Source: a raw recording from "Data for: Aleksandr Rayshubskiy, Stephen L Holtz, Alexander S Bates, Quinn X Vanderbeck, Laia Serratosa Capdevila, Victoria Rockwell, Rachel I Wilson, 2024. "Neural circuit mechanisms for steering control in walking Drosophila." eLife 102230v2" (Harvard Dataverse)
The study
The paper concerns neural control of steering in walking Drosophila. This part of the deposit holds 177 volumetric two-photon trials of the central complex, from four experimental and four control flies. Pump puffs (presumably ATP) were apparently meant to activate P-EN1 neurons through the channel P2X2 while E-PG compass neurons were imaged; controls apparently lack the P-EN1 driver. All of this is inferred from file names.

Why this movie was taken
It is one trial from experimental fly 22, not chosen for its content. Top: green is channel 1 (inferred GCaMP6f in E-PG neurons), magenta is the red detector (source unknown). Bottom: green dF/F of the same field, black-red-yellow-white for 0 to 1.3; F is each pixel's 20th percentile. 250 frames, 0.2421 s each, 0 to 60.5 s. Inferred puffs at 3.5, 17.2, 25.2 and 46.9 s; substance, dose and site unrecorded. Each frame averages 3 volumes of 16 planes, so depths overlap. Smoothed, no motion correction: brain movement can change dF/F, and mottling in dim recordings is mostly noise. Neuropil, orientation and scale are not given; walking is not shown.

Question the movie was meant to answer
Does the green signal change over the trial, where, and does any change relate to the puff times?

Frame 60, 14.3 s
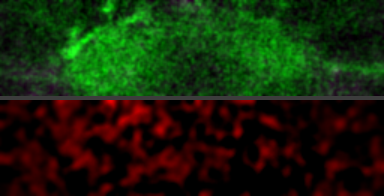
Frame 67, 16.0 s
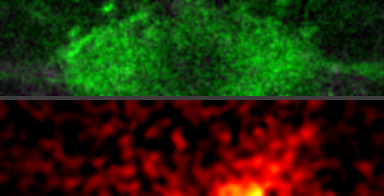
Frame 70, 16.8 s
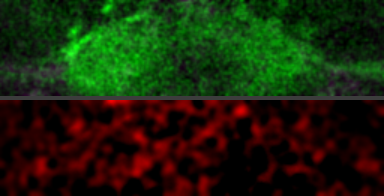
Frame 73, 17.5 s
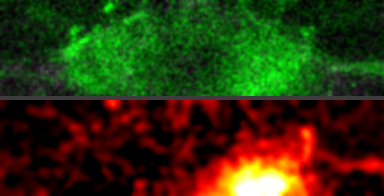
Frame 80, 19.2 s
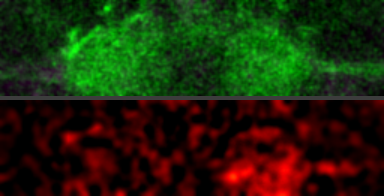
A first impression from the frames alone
The second burst changes place within the flank: it starts at the edge, then withdraws from the gap and fills the upper and outer flank. At 17.3 s the rise is a narrow focus at the edge. At 17.5 s it is hottest at the edge and spreads toward the gap. By 19.0 s its border on the gap side has drawn back, the signal reaches much farther up the flank, and it has steep sides with streaks. Simple fading of a fixed pattern should keep its shape. A shift like this could be the P-EN-driven displacement the experiment appears to look for, but small and inside one flank; the notes mainly read the bursts as amplification in place. A similar edge-to-outer change appears between 10.2 and 11.4 s without a puff, so it may be a general property of the bump's movement.

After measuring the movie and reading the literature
Puff burst edges outward as it fades
In one fly's brain compass, activity flares near the cut-off edge of one side after a chemical puff and, about 1.4 s later, what remains sits slightly farther up that side; this looks like a small version of the jump and return in the source paper, though a control fly also shows small shifts.

Tests that came out against the reading, or could not be run, come first. In control fly02 activity also sits at a different place after puffs, farther out in 5 of 5 scorable cases, on the opposite flank with unknown orientation. Walking, single planes and the bottom of the ring are not available. So whether these small shifts need P-EN1, and whether turning causes the recovery, stay untested.

The compass neurons carry one patch of activity, the bump, whose place on a ring stands for heading. The source paper puffs ATP on P-EN1 neurons to make it jump; the fly then often turns and the bump returns.

The reader's observation holds. In unclipped data the second burst starts at the cut-off edge, keeps an upper/edge ratio of 0.2-0.3 through frame 77 and reaches 0.49 and 0.59 in frames 78-79; the gap side loses signal, its border moving clearly only in frame 79. The upper flank brightens again while the edge stays below its peak. Mean position moves from 22.6±0.4 to 25.6±0.6 uncalibrated degrees, about 4 sigma, and image shift predicts the opposite sign. It is slight: a fixed profile carries 98.8% of the power, and by halves only 1 of 3 scorable puff bursts moves outward, one moving the other way.

The reader's direction probably needs reversing. The outward shift comes 1.4-1.8 s after the puff. In fly 22, early activity lies at 21.4-24.5 degrees after 5 of 5 puffs in two trials, against 25.9-29.8 in all 11 unprompted runs, and brightness does not explain it. Later it is farther out in 4 of 5; the 25.2 s burst is too dim to judge. Only 3 of 5 had activity to compare beforehand, and the flank was dark just before the 17.2 s puff. My reading is a pull toward the edge, then recovery, about 60%. Ordinary bump movement is the main rival: an unprompted rise also drifts outward, 3 sigma.

Could the processing make it? Each frame averages three volumes and all planes, so depths overlap and activity moving between depths could look like a shift in the plane. Registration and scaling leave the effect, but a focus change is not excluded, since the other flank rises 1.5-2 sigma at frame 79.

Larger position changes follow 5 of 6 scored puffs in fly 19 and 3 of 3 in fly 23. Jump, repeated destination and return are in PMC12279373; what is left is a few degrees' shift in one fly.

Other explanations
1. Ordinary bump movement, or a puff effect not requiring P-EN1 (about 25%). For: unprompted rise f42-52 moves 24.9 to 27.1 deg, 3.0 sigma; a control burst moves 7 sigma; control shifts after puffs. Against: in fly 22 the 5 puff bursts and 11 unprompted runs do not overlap in position.
2. Places with different decay speeds, nothing moving (about 10%). For: fixed profile explains 98.8%; depths overlap. Against: the upper flank brightens again f76-79; the 25.2 s burst drifts the other way while fading, 22.4 to 18.6 deg.
3. Brain movement or focus (about 4%). In-plane shift slopes predict the opposite direction and the effect survives registration. The other flank rises 1.5-2 sigma at f79, so some focus change is possible.
4. Clipping or noise (about 1%): unclipped, about 4 sigma, optimistic because frames were picked by eye.

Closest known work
PMC12279373 (opened in part; source and nearest): same experiment, repeated jump destination and return. Differs: position in eight whole-ring sectors. Left over: a few degrees' shift inside one flank, in one fly.
PMC5440168 (passages opened; Turner-Evans 2017): P-EN activity leads E-PG activity; bump amplitude but not half-width varies with turning. No P-EN ATP puff in those passages.
PMC10881397 (passages opened): ATP/P2X2 in PFL2 cells, another cell type.
PMC10881393 (passages opened): no P2X2 stimulation found there.
Green et al. 2019, cited by the source for the method: not found in the searches, not opened.

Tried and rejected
My first draft called the control position unchanged at most puffs, from a coarse column centroid; the finer measure shows shifts in the control, so that claim is withdrawn as evidence for P-EN1 dependence. Column centroid in fly 22: noisy when the flank is dim, not used. Frame-wise p values: frames not independent; replaced by event counts and shifted puff times. Two scripts failed and were redone. Red channel: flat, no puff mark. The position measure does find large real movement: 23 sigma in fly 19. Not possible: single planes, walking, whole ring.

